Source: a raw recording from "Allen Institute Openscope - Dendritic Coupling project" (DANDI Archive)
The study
Predictive coding theories disagree on whether coupling between a pyramidal neuron's distal apical dendrites and its soma weakens or strengthens when visual input matches prediction. Mice were habituated to Gabor-patch sequences and natural movies, whose patterns were violated in later sessions, while two depths were imaged at once.

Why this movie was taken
It is one of many recordings, not chosen for what it shows, so it may be uneventful. An awake, head-fixed male mouse (660986, Rbp4-Cre;Camk2a-tTA;Ai93, 92 days old) could run on a wheel; recorded speed is 0 to 1 cm/s. Layer 5 pyramidal neurons of anteromedial visual area express GCaMP6f (brighter when calcium rises). Left: nominal depth 22 µm, aimed at apical dendrites. Right: 352 µm, aimed at cell bodies. Contrast is fixed, but set separately per panel; a bright cell can ghost at the same spot in the other panel. Gabor sequences ('rotate' block; four 0.3 s images, then 0.3 s blank) run throughout, with surprise sequences at 7.8-10.5, 28.8-31.5 and 48.3-50.2 s. The clip lasts 50.17 s: 160 frames, about 0.31 s apart, each averaging three 9.5 Hz raw frames, which blurs fast events. The authors motion-corrected and denoised the data. Scale not recorded; orientation may be rotated or mirrored.

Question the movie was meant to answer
How does calcium activity in each plane behave during regular and surprise sequences, and are the two planes related?

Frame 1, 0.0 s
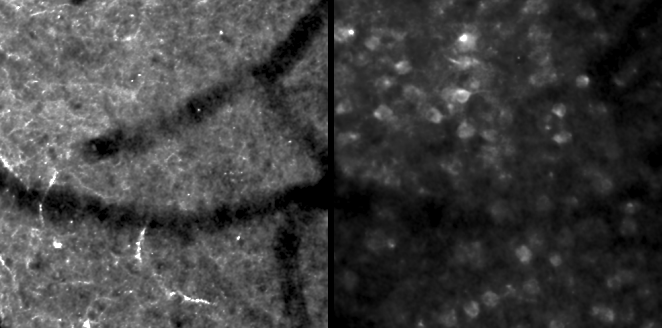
Layer 5 pyramidal neurons in a higher visual area are sampled at two levels: their apical tufts just under the pia, and their cell bodies more than 300 µm below. Classically, feedforward input arrives mainly on basal and perisomatic dendrites, while feedback from other areas reaches the tuft in layer 1. Back-propagating spikes and dendritic calcium spikes link the two compartments, and the experiment asks whether that coupling changes when a learned Gabor sequence is violated.

At the start, the regular sequence is running and no surprise has occurred. In the superficial plane, a dense mesh of fine processes surrounds pial vessels, which look dark because blood lacks GCaMP6f and absorbs light. A few short, beaded dendrite segments stand out, probably from strongly expressing or currently active cells. In the deep plane, scattered somata show cytoplasmic rings around dimmer nuclei, the usual sign of indicator kept out of the nucleus, and some show the base of a process. Dim bands there roughly match the vessels above, so weak signal beneath them need not mean quiet neurons.

Two compact spots and one soma are especially bright, but a single frame cannot separate high calcium from high expression, and no tuft can yet be assigned to a soma.

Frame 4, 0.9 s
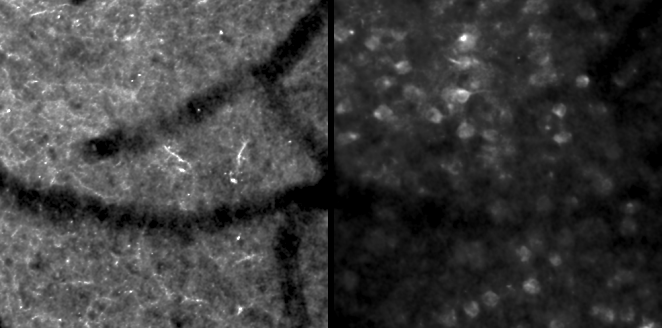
Separate groups of tuft branches take turns with calcium transients while the regular sequence runs. The beaded segments beside and across the lower vessel, with a compact spot that may be an apical branch cut in cross-section, fade together to near background by 0.6 s. So they were bright mainly from raised calcium, not strong expression. As they fade, two segments between the vessels appear at 0.6 s and peak at 0.9 s, together with a spot beside them and a short piece below the lower vessel. Shared timing across spaced branches suggests one neuron's tuft, or a few coactive cells, rather than isolated synaptic inputs.

In the deep plane, a soma cut by the plane's corner rises at 0.6 s and peaks at 0.9 s in step with these branches, which fits back-propagating spikes or a dendritic calcium spike in one cell. Another lower soma peaks one frame earlier, at 0.6 s, and is already dimmer at 0.9 s, so it matches the branches less well; its neighbour had dimmed along with the first dendrites. Most somata barely change. Single pairings at this sampling establish neither shared identity nor direction. With no surprise yet, this is baseline activity.

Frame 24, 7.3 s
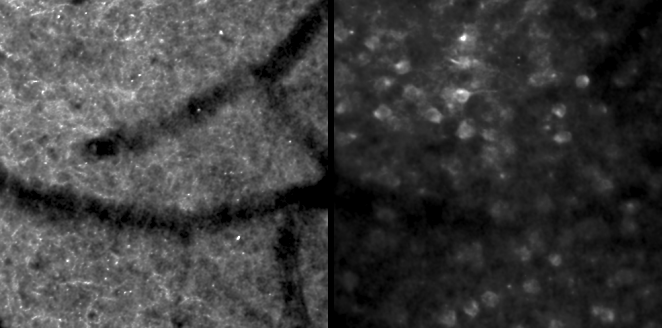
The layer 5 population stays sparsely active through about four regular sequences, with brief events in single cells rather than a shared response to each repeat. The tuft branches that lit up between the vessels are back at background by 1.9 s, as expected once calcium is cleared, and most of the superficial mesh then stays quiet. A soma low in the deep plane flashes at 2.8 s without visible tuft activity.

The lower soma that flashed at 0.6 s has dimmed by 1.9 s, then flares more strongly from 4.7 to 5.0 s and is dim again by 6.3 s, probably after another spike burst. The branches between the vessels do not light up with it, which weakens any pairing of the two. A different branch, at the edge of the superficial plane, rises with it over the same two frames, but again this is one coincidence. Another soma, at the deep plane's edge, is brightest at 6.0 s and half as bright at 6.3 s. A compact spot beside the upper vessel's side branch, perhaps a dendrite seen end-on, flashes in the same frame.

The surprise is still to come, so this sets the baseline.

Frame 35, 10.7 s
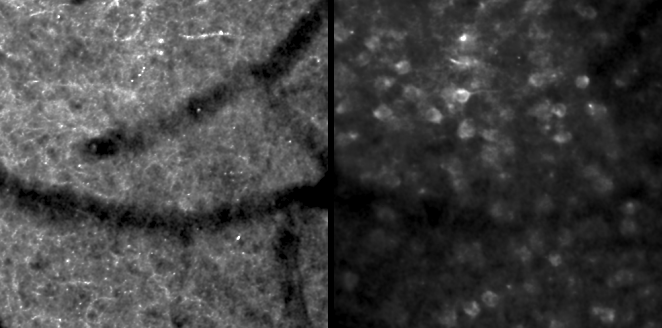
The first surprise sequence brings brief calcium events in a few tuft groups and somata, not a population-wide response. From 8.2 to 8.5 s, several branches around the blind end of the upper vessel light up together, and a soma in the deep plane, roughly below them near the shadowed band, rises over the same two frames. By 8.8 s the branches are almost at background and the soma is half recovered. This is a good candidate for one neuron's coupled soma and tuft, probably linked by back-propagating spikes, a dendritic calcium spike or both. The order is unresolved, and one coincidence cannot prove identity.

At 10.1 s, other tuft branches activate as a process in the deep plane brightens; a short superficial segment directly above that process may be its ghost, but the longer branch is not. By 10.7 s, just after the surprise ends, these superficial branches have faded, a neighbouring long branch and beaded segments are bright, and a different soma near the deep plane's edge has brightened. Turnover like this also occurred during regular sequences, so a single surprise cannot show that the violation drove it.

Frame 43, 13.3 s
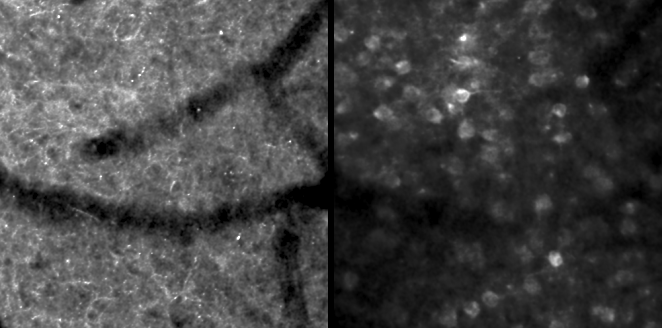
The tuft event that began around the end of the surprise dies away, and layer 5 returns to sparse firing as the regular sequence resumes. The long superficial branch and some nearby beads stay bright at 11.0 s, when a branch farther toward the edge joins them. By 11.7 s most have faded, as calcium is cleared and GCaMP6f unbinds. A spot at the long branch's end and one row of beads persist, probably from strong expression or sustained calcium.

In the deep plane, a soma-sized patch beside a steadier cell and a diffuse profile near the edge are also bright at 11.0 s and dim by 11.7 s. Their shared timing with the tuft fits coupling, but also separate coactive cells.

After a quiet spell, a lower soma flares at 13.3 s, probably from a spike burst, and another above it brightens more weakly. A thin process crossing the lower vessel also becomes clearer, an unproven pairing. Nearly 3 s after the surprise, this looks more like ongoing activity than a direct response.

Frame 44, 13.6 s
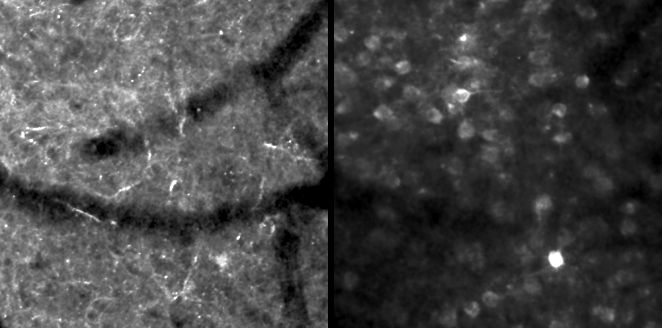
Many spaced apical branches now fire together as one deep soma reaches its strongest calcium signal in this interval, the clearest sign so far that the two levels can be active together. The lower soma, already rising at 13.3 s, brightens until it saturates, hiding its nucleus, and a thin neurite beside it is faintly visible. This suggests continued spiking, while most other somata change little; the one above it brightens along its process.

In layer 1, the branch across the lower vessel strengthens, and others light up between the vessels, near the blind end and below. One broad tuft with back-propagating spikes or a dendritic calcium spike could explain this, as could several coactive neurons, some with somata outside the plane. The soma rises before most of these branches, but slow sampling and kinetics leave spike order open. The superficial patch at the bright soma's position is probably its ghost.

The sequences are regular, so strong joint activity needs no violation. The mouse is moving slightly, with a mean wheel speed of 1 cm/s over 12.5-15 s, the first nonzero value in the clip. In primary visual cortex, locomotion raises somatic and tuft activity alike (PMC6974354), so arousal or movement may contribute here.

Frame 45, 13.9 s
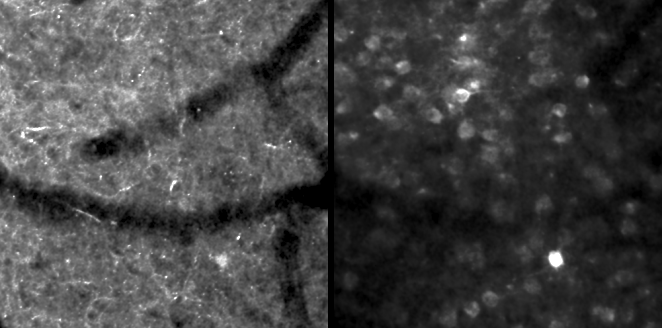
Calcium falls across most of the tuft within one frame, while the lower soma stays saturated. The branches between the vessels and below the lower vessel fade together, and the one crossing that vessel weakens. This shared decline supports a common event, in one tuft or several coactive ones, over scattered synaptic inputs. A branch toward the plane's edge, beyond the blind vessel end, strengthens slightly instead, so it either keeps calcium longer or belongs to another cell. In primary visual cortex, calcium signals decay faster in layer 5 dendrites than in the soma (PMC6974354), so the lower soma could still own many of these branches; saturation hides whether it is still spiking or already recovering.

The soma above it dims in the same interval, along with its process, matching the tuft's time course better. That makes it an equally plausible partner on timing alone.

Meanwhile a compact profile beside the steady, ring-shaped soma brightens, probably a separate small cell or dendrite starting its own event. The superficial patch persists with the saturated soma, consistent with a ghost.

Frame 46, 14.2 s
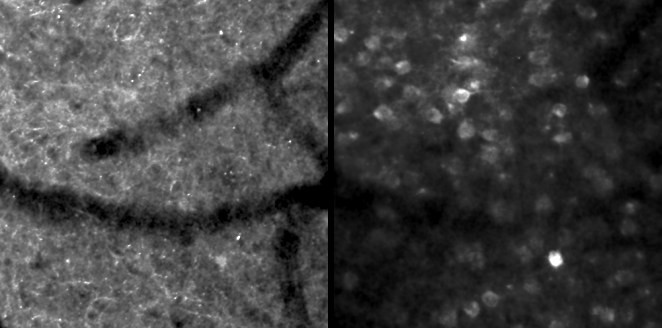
The shared tuft event is ending as calcium is cleared from the branches, with little sign of renewed dendritic spiking. The long process across the lower vessel, still bright at 13.9 s, is now a faint thread, and the beaded cluster toward the edge, the curved branch above the vessel and short segments elsewhere fade with it. Their outlines remain at low signal, so these dendrites are still in the plane and have lost calcium, not moved out of focus. A near-synchronous return favors one global event, or several coactive tufts, over separate local inputs.

The lower soma is still partly saturated, but its probable superficial ghost, which is not saturated, dims clearly. If it is a ghost, somatic calcium is probably already falling too, only more slowly than in the tuft. That keeps this cell a possible partner but does not prove it. The compact profile beside the steady soma dims only slightly, so its calcium stays high after the tuft has recovered, as expected if it belongs to another cell.

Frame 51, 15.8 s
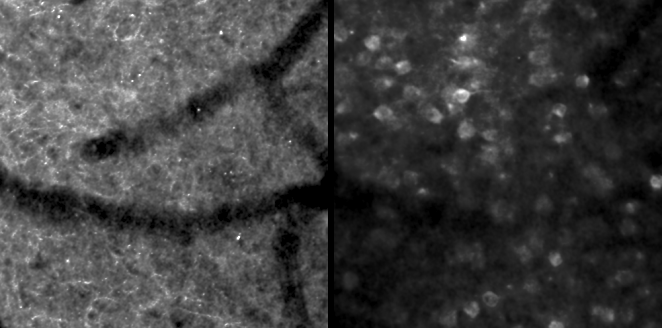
The lower soma recovers from its burst while activity passes to other cells, as expected of sparse layer 5 firing during regular sequences. It drops out of saturation at 14.5 s and keeps dimming to a modest level by 15.8 s, with no sign of renewed spiking. The tuft had faded about a second earlier, so the soma cleared more slowly. The superficial patch above it disappears as it dims, which strengthens the ghost reading.

A soma in the upper deep plane then brightens, peaking at 14.8 s together with a compact profile near the shadowed band, while a small beaded tuft cluster above the lower vessel flares from 14.5 to 14.8 s. The soma at the plane's edge that was active at 6.0 s rises next and peaks at 15.1 s. The compact spot beside the upper vessel's side branch flashes with it again, a rare repeated pairing, though only one small spot is involved. A different short branch beside the upper vessel and a spot between the vessels flash in the same frame. The tuft is dark again by 15.5 s, but the edge soma decays more gradually.

Repetition makes somatodendritic coupling more likely for the edge soma; for the others, overlapping events in separate cells remain as likely.

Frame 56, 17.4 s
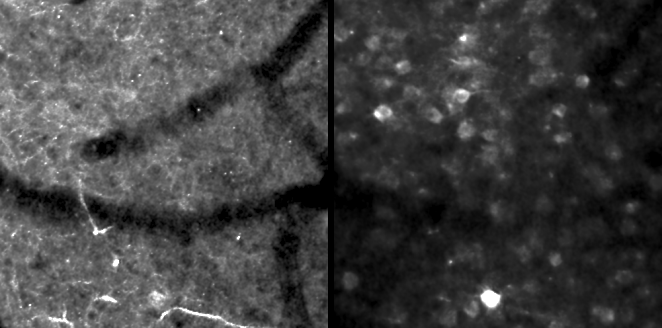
After a quiet second, one layer 5 neuron probably fires a strong burst that involves both its soma and its tuft. From 16.1 to 16.7 s, earlier somatic transients fade and the tuft stays dim. At 17.0 s a ring-shaped lower soma brightens as several branches light up: one crossing the lower vessel, a compact spot, a curved segment and long processes below. By 17.4 s the soma saturates, filling its dark center, and the branches strengthen.

The branches lie around the soma's lateral position and rise with it over two frames, making this the strongest candidate yet for one coupled cell. Back-propagating spikes, probably joined by dendritic calcium spikes, would explain it; coactive neighbours remain possible. Another soma peaks at 17.0 s and then dims slightly, fitting the still-rising tuft less well.

The superficial patch over the saturated soma, and the new deep specks matching bright branches, are probably ghosts. The sequence is regular, so no violation was needed.

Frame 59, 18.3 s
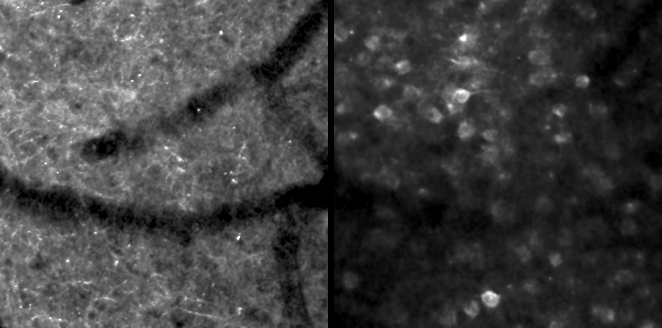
The burst that filled one lower soma and a set of tuft branches is over, and both compartments recover together, the soma more slowly. The process crossing the lower vessel, the compact spot, the curved segment and the long processes below all dim by 17.7 s and are mostly faint by 18.0 s. The soma is still saturated at 17.7 s, then its ring returns and keeps dimming to 18.3 s. Shared onset and decline across these branches strengthen the case for one coupled cell, with thin dendrites probably clearing calcium faster, but coactive neighbours are not excluded. The superficial patch over the soma and the deep speck under the compact spot fade with their bright partners, as ghosts should.

At 18.3 s a different group activates, and it is the same one that fired at 0.6-0.9 s: the two segments between the vessels, the spot beside them and the short piece below the lower vessel. The soma cut by the deep plane's corner rises with it again, more weakly than before, as do the branches. A repeat across these spaced branches makes one neuron's tuft the simplest reading, and the corner soma its best candidate. The lower soma that flashed at 0.6 s stays quiet, so it is probably not the owner.

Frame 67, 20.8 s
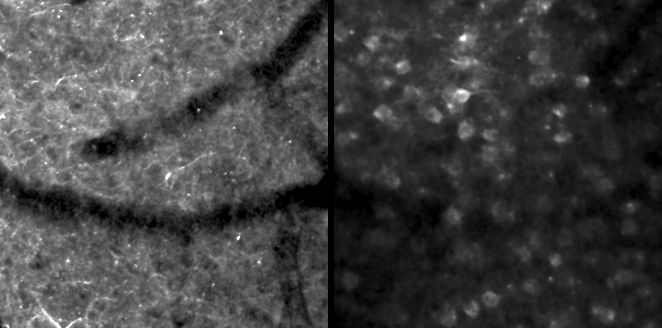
Layer 5 passes through about a second of quiet, then several tufts and somata activate within a fraction of a second, still during regular sequences. The segments between the vessels fade by 19.2 s and the lower soma drops to its resting ring, so the previous bursts have cleared.

By 20.5 s a thick-ended process between the vessels lights up and tapers into a thin branch, probably an apical trunk giving off a tuft dendrite. It stays bright at 20.8 s, when a stout forked dendrite at the superficial plane's edge and a long branch above the blind vessel end also flare. Whole branches filling with calcium fits back-propagating or dendritic calcium spikes better than single synaptic inputs.

Two deep somata peak at 20.2 s and one at the plane's edge at 20.5 s, so they dim as most of the tuft still rises. Another, in the vessel's shadow, appears at 20.5 s and peaks at 20.8 s, the same course as the forked dendrite and the closest match here. These probably include several cells, some with somata outside the plane. Strong tuft activity again needs no violation, but it again falls in a period with slight movement (1 cm/s averaged over 20-22.5 s), as the event at 13.6 s did.

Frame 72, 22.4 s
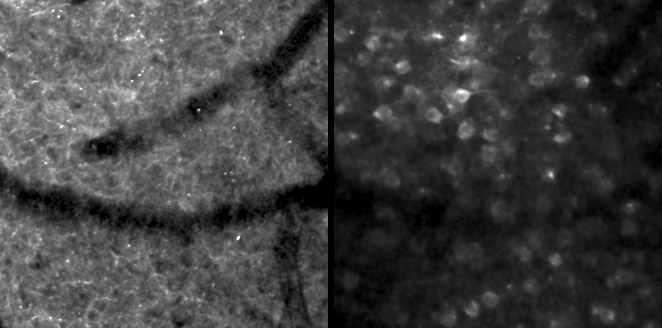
The tuft burst is over almost as soon as it peaked, and layer 5 returns to brief events while the regular sequence continues. The tapering process between the vessels and the long branch above the blind vessel end have mostly faded by 21.1 s. The forked dendrite at the edge is at about half its peak then and gone by 21.5 s; the soma in the vessel's shadow falls in step or slightly later, which keeps it a possible partner for that dendrite.

At 21.5 s the lower soma of 0.6 and 5.0 s brightens for about one frame, probably after a few spikes. The branch group between the vessels, with its piece below the lower vessel, activates for the third time, rising at 21.5 s and brightest at 21.8 s. The soma at the deep plane's corner rises and peaks with it, as it did at 0.9 and 18.3 s. No such match holds for the lower soma, which was silent at 18.3 s and fired at 5.0 s without these branches. Three joint events make the corner soma and this group the strongest soma-tuft pair so far, though tracing would be needed to prove it.

At 22.4 s two compact deep profiles flash, one beside a steadily bright cell. They may be small somata or apical trunks cut across. No bright tuft structure lies at their positions, so ghosts are unlikely, and no clear tuft event accompanies them.

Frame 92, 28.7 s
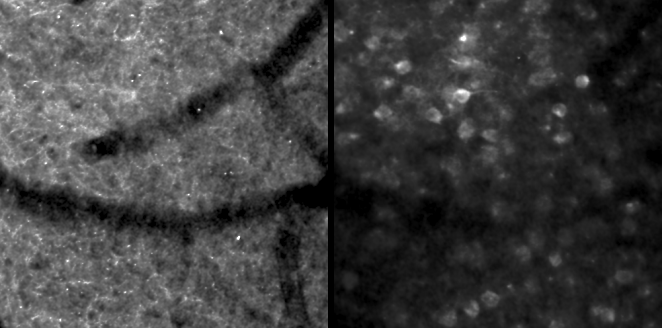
Layer 5 returns to isolated somatic events during the regular sequences, and strong somatic calcium now appears without an obvious tuft partner. The two compact deep profiles are back near baseline by 23.3 s, so their events were brief. At that moment a branch near the superficial plane's edge and a process below the lower vessel brighten, while a diffuse lower soma, probably slightly out of focus, rises too. All have faded by 24.6 s, a coincidence that permits coupling but cannot assign these branches to that cell.

A soma in the central cluster then flares at 26.5 s and is back to rest by 27.4 s. Two well-separated somata follow, one flaring at 27.1 s and the other at 27.4 s; both are falling by 27.8 s and are near rest at 28.7 s. They probably fired spike bursts. The only superficial signals with them lie directly over the two somata and are probably ghosts, while the tuft mesh stays quiet. In primary visual cortex, about 40% of layer 5 somatic events fade before the tuft (PMC6974354), so weak invasion is plausible, but the cells' tufts may also lie outside the plane.

The next surprise is about to begin, so its baseline is a fairly quiet tuft with two somata still recovering.

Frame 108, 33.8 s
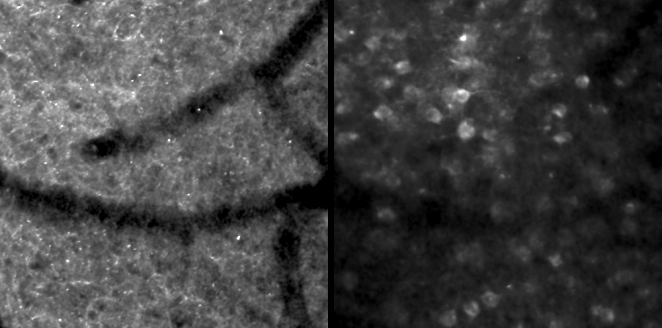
The second surprise again brings turnover among a few layer 5 cells rather than a population-wide response. A soma in the upper cluster brightens alone at 29.7 s. At 30.3 s, whole beaded branches below the lower vessel and beside its descending neighbour fill with calcium, while a compact deep profile flashes roughly beneath them. No bright branch matches its position, so it is probably an apical trunk or small soma, not a ghost. By 31.2 s both are dim, and a lower soma near the deep plane's edge nears saturation as a separate set of beads and short branches lights up nearby; the spots directly over it may be its ghost. These pairs fit back-propagating or dendritic calcium spikes, but remain single coincidences.

After the surprise, a central soma rises from 32.2 s and peaks at 32.8 s, with a small superficial patch that is gone by 33.8 s. The soma in the vessel's shadow that was active at 8.5 s reaches the same brightness again at 32.8-33.1 s, but the branches around the blind vessel end that lit up with it then stay dark. Either its spikes failed to invade the tuft this time, or those branches belong to another cell, so the pairing at 8.5 s is weakened. Similar joint events occurred during regular sequences, so the violation need not have caused these.

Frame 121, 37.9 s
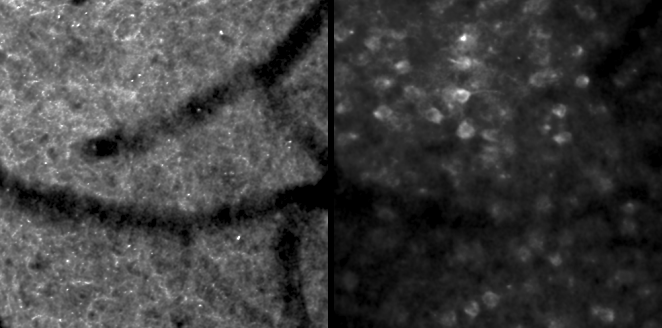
Layer 5 settles back to sparse, single-cell activity as regular sequences resume after the surprise. The soma in the vessel's shadow, still bright at 33.8 s, fades to a faint outline as its calcium is cleared, while the central soma changes only slightly.

The clearest new event is in a compact soma on one side of the central cluster. It brightens a little by 35.0 s, is close to saturation at 36.0 s, has largely fallen by 36.6 s and is near baseline by 37.2 s, probably after a short spike burst. A short profile across the cluster also flashes at 36.0 s, and another near it peaks at 37.5 s and is already dimmer at 37.9 s. In layer 1 only short, weak segments brighten around 36.0 s, with no comparably strong branch-wide event, so this cell's spikes may have raised little calcium there, or its tuft may lie outside the plane.

The neighbouring soma with a thin neurite barely changes, so its steady brightness probably reflects strong expression more than firing. More than four seconds after the violation ended, nothing suggests a delayed population response.

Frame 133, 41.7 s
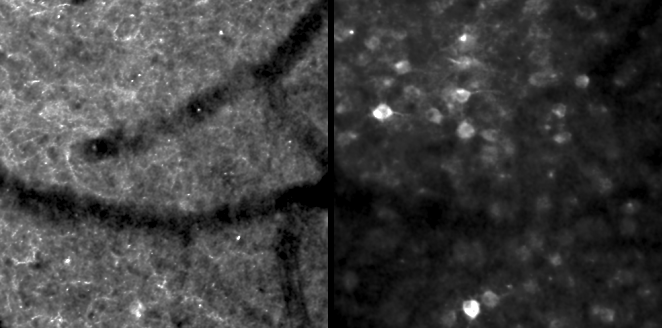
After mostly weak, brief events, at least two layer 5 neurons probably fire strong bursts within the same 0.6 s, as several tuft branches fill with calcium. The sequences are still regular. At 38.8-39.1 s a soma in the lower vessel's shadow flashes while short segments above the blind vessel end brighten. This is the cell above the one that saturated at 13.6 s; it is brighter now, but none of the branches of that earlier event lights up, so it was probably not their owner. At 40.1 s the lower soma that burst at 17.4 s brightens to about a third of that level, also without its branches; weaker spiking may not have reached the tuft.

At 41.0 s the tuft is quiet. At 41.3 s one soma in the upper group and one lower soma are bright, and by 41.7 s the lower one saturates and fills its dark center while the upper one saturates only in part. A thin neurite appears beside the upper one. A curved branch near the blind end and scattered branches below the lower vessel all rise together at 41.7 s, which fits back-propagating or dendritic calcium spikes, but with both cells active no branch can be assigned, nor the order resolved. Superficial patches directly over the two somata are probably ghosts, not tuft activity.

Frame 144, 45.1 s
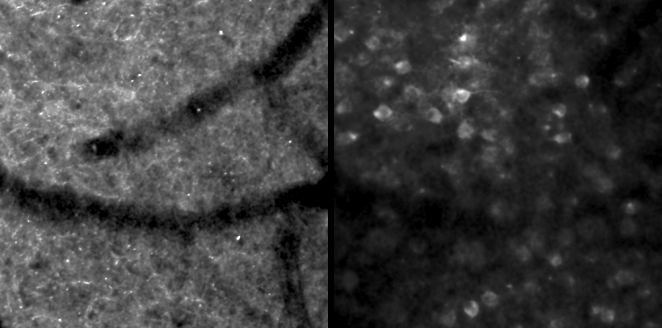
The two active layer 5 neurons separate in time, and only one still follows the tuft. The lower soma and all the active branches, both near the blind end and below the lower vessel, strengthen together to 42.0 s. The branches have mostly faded by 42.3 s, while the soma stays saturated to 42.6 s before falling back toward its resting ring. That fits one tuft clearing faster than its soma. However, a neighbouring lower soma, the one that burst at 17.4 s, rises modestly at 42.0 s too, and two of its branches from that burst are among those active. It may own part of this group.

The upper soma dims slightly, then surges at 42.9 s with its center filled and a clearer neurite, probably from renewed spiking, before decaying. The curved branch near the blind end does not light up again. It may belong to another cell, or this burst may have invaded the tuft weakly; either weakens its pairing with the upper soma. The superficial patches peak close to their somata, at about 42.0 and 42.9 s, supporting the ghost reading.

Sparse firing then resumes: a soma toward the edge flashes at 44.2 s, and a compact profile at the opposite edge brightens at 45.1 s, without a clear tuft event.

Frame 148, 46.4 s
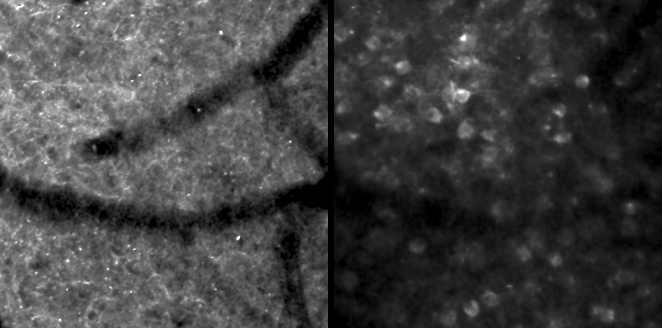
Layer 5 mostly clears calcium from its last events, then a few cells start new, modest ones, still within regular sequences and about two seconds before the third surprise. A ring-shaped soma near the deep plane's edge and the compact profile below it dim over several frames. This slow somatic decay, without renewed flares, suggests their spiking had largely stopped.

At 46.4 s, a soma just below the shadowed band, nearly invisible until then, shows its ring, and a patch beside the steadily bright central soma brightens. Both probably reflect a few spikes rather than a strong burst. A short, thin profile beside the dimming ring-shaped soma also appears faintly from 46.1 s; because it rises as that soma falls, it more likely belongs to another cell.

The tuft shows no clear branch-wide event. These weak somatic rises may not have raised visible calcium in layer 1, or their tufts may lie outside the plane.

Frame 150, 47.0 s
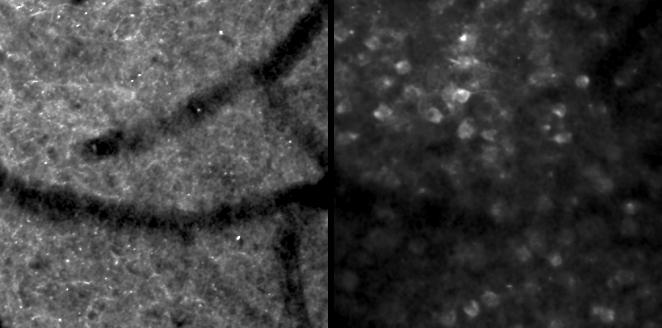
Layer 5 clears the small calcium rises of the last interval, with only one further brief event about a second before the third surprise. The soma just below the shadowed band, whose ring appeared at 46.4 s, is already weaker at 46.7 s and almost lost in the background by 47.0 s. The patch beside the steadily bright central soma dims over the same frames. Such short, small transients fit a few spikes in each cell, with no sign of continued firing. A short profile above the central soma, just rising at 46.4 s, is brightest at 46.7 s and nearly gone by 47.0 s, so single events still follow one another.

In layer 1, no branch fills with calcium. Instead, the fine mesh around the blind vessel end, which had brightened diffusely by 46.4 s, drops back by 47.0 s. The drop exceeds the usual frame-to-frame variation and may reflect falling summed calcium across many unresolved tuft processes or axons. The next surprise will therefore probably start from a fairly quiet baseline in both planes.

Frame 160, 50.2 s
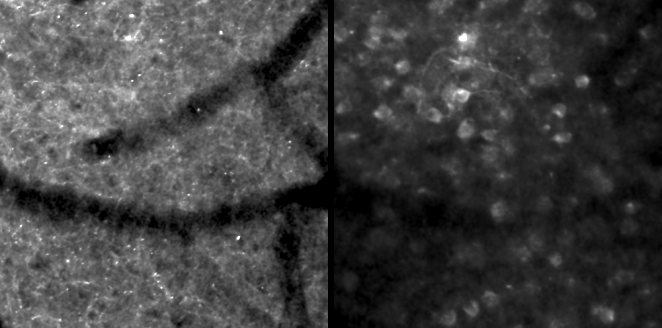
During the third surprise, layer 5 stays nearly quiet until close to the end, when fine dendrites or axons in the deep plane fill with calcium. Through 49.5 s the main change is a soma at the edge of the shadowed band, rising gradually from about 49.2 s. By 50.2 s, long thin processes, only faint at 49.8 s, curve around the central cluster as a compact, already bright profile above it flares in the same frame. Calcium along whole neurites suggests a spike burst, perhaps in that profile's cell, but the nearby somata barely change, so the source may lie outside the plane.

In layer 1, a row of beads below the lower vessel lights up by 50.2 s, fitting a branch-wide dendritic event, but no soma beneath it brightens comparably. The superficial patch aligned with the flaring profile is probably its ghost.

Across all three surprises, activity stays sparse and resembles the regular sequences. One branch group and the corner soma fired together three times (0.9, 18.3 and 21.8 s), all in regular sequences, so coupling is likely in that cell. Most other pairings did not repeat, and none shows whether violation changes coupling.

